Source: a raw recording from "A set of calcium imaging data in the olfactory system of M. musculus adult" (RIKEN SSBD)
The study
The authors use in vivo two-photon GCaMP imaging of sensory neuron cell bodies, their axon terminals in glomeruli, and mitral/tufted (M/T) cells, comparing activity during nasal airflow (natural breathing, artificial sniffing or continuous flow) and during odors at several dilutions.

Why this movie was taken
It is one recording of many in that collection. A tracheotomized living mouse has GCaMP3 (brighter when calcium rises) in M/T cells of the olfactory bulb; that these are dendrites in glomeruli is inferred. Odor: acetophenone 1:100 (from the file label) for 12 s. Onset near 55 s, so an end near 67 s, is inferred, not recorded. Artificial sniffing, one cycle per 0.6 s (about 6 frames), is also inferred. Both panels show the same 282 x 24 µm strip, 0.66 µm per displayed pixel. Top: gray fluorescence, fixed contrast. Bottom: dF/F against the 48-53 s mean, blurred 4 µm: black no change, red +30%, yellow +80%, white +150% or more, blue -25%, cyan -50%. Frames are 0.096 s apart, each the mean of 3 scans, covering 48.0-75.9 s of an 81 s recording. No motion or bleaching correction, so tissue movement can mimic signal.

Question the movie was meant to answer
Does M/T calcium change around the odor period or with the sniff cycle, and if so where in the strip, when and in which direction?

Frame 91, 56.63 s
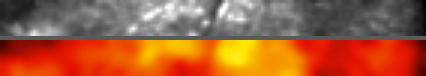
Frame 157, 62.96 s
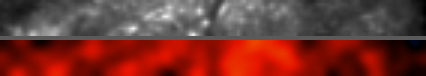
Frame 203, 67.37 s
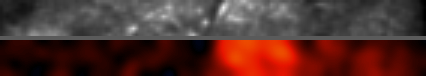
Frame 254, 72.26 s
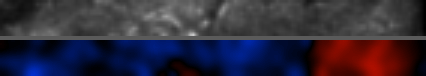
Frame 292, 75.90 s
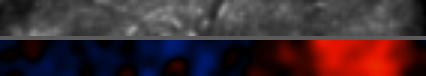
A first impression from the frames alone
M/T dendrites in one glomerulus-sized stretch switch on as odor ends and stay on for at least 8 s. Seen: the stretch steps from about 13% to 25% within 0.4 s near 67.7 s, as neighbouring pulses shrink. It stays well above its pre-odor mean to the end, with sharp edges, and reaches about 36% at 75.04 s. The notes report the same rise in three other recordings. Inference: a true offset response, from release of inhibition, recovery of suppressed sensory input, or a change in intrinsic excitability. Its duration is far longer than GCaMP3 decay. A reproducible focus change at odor end is the main rival.

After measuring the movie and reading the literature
A neighbouring glomerulus brightens when the odor stops
In the smell centre of a mouse's brain, one small patch brightens around the time an odor is thought to end and stays brighter to the end of the clip in all four repeats (the step is weak in one); its cause is untested, and a similar odor-off response is already published.

Tests that would tie this to odor end could not be run: there are no blank trials, valve record, varied odor durations or calcium-insensitive channel. What follows is what the pixels show in four movies of one field and one odor.

Mitral and tufted cells send dendrites into glomeruli, where they receive input from smell neurons. In this strip a left field and a strong central group brighten at odor onset and decline, the centre pulsing with the 0.6 s sniff. A dimmer stretch about 55-59 µm wide to the right brightens at onset too, settles, then rises again as the others fall.

The second rise is real in the pixels. The dF/F panel gives about 13% late in the odor and about 25% near 67.7 s, as the first reader said. The raw step is +0.17, +0.24 and +0.16 in movies 17-19, beyond the largest pre-odor fluctuation (+0.08); movie 20 gives +0.08 and fails that test. Relative to adjacent tissue the step is clear in 4 of 4. In 4 of 4 the signal stays above its pre-odor maximum to the end of the clip, though all four dip at 70.6-72.4 s.

Lateral shifts are below 0.6 displayed pixel and neighbouring tissue does not brighten, so a focus change is unlikely but not excluded. Averaging and blur cannot create an 8 s local change.

The timing is the weakest part. The rise precedes the fall of the central group in 2 of 4 movies, and across trials it is tighter on the scan clock (0.19 s) than relative to odor onset (0.48 s) or the central fall (0.86 s). A fixed valve time would give this, but so would a scan-locked event.

The best explanation is a sustained OFF response of one glomerulus. Its cause is untested. Relative to the gap, the stretch is level with or slightly below its pre-odor value late in the odor, so masked suppression is possible but not shown. Its post-odor sniff modulation is clear in only 1 of 4, which leans weakly away from renewed sensory drive.

This kind of response is in print. PMC13066794 images M/T dendrites in mouse glomeruli, with acetophenone among the odors, and reports glomeruli active after odor offset for seconds or longer. PMC3578271 reported rare glomerular OFF responses. What remains here is the same kind of response with a steady, inferred artificial sniff. The probable source paper could not be read. I score it low.

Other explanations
1. Reproducible axial focus or tissue shift at odor end, about 10%. Against: small lateral shift; the R structure index drifts from odor onset with no consistent step at 67.4 s; gap and field edge do not rise (edge step -0.005 to +0.063). For: fine structure in L changes around 69-72 s, template correlation never recovers fully, and axial motion cannot be excluded.

2. Residual low-concentration odor on a high-affinity glomerulus, or recovery of adapted or antagonised sensory input, about 25% as the cause of a real rise. For: R may be partly active at odor onset; movie 18 has clear post-odor sniff modulation. Against: no decay by the end in movies 17-19, and C's large sniff pulses end.

3. Event locked to scan time rather than odor end, about 8%. For: tightest timing is on the scan clock. Against: it occurs about 12 s after onset as C falls. Valve and scan time are not separable in these trials.

4. Noise or spontaneous slow waves, about 4%. For: R fluctuates slowly after odor and the movie 20 step is within the pre-odor range. Against: 4 of 4 stay above that range.

5. Hemodynamic or intrinsic optical change: not testable; judged unlikely from size and confinement.

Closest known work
PMC13066794 (iScience 2026; passages read): closest. Two-photon GCaMP6f imaging of mouse M/T dendrites in glomeruli, acetophenone among the odors; distinct glomeruli active after offset, ON and OFF anticorrelated, post-odor activity for seconds and up to the inter-trial interval; release of odor-evoked inhibition suggested. Differs: awake mice, 5 s odors, GCaMP6f; here a tracheotomized mouse, inferred artificial sniffing, 12 s odor, GCaMP3. What is left as new: only that such a response is compatible with a steady 1.665 Hz sniff rhythm.

PMC3578271 (2013; passages read): juxtaglomerular cells and glomerular regions with OFF responses (2% of 91 glomerular regions); cell OFF timing followed odor duration. Differs: OFF rises in cells described as transient; not confined to M/T cells.

PMC11908152 (passages read): M/T glomeruli with non-monotonic concentration responses (abstract); the search terms found nothing on offset responses.

PMC7335155 (not opened, abstract): antagonism in sensory neurons; bears only on the sensory-recovery rival.

PMC4585128 (not opened, abstract): M/T glomerular habituation to prolonged odor; bears only on the decline during odor.

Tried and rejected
Focus or drift: registration and template correlation found no R-specific step, but correlation also changes with activity, so axial motion is not excluded. Duplicate frames: none. Clipping or saturation: none in R. Light spill from neighbours: they fall as R rises. Increased sniff locking as proof of sensory drive: clear in 1 of 4 only. Trial-by-trial timing to show odor-end locking: failed; R does not track onset or C's fall across trials and is tightest on the scan clock.

Display and averaging: three-scan means (0.096 s) and a 4 µm blur cannot make an 8 s, 55 µm change, and the gray panel shows it without the baseline division. They do blur edges and onset. The percentages depend on black level and the 48-53 s baseline. The clip shows only 48.0-75.9 s of 81 s, so spontaneous episodes before 48 s and the end of the rise are unseen.

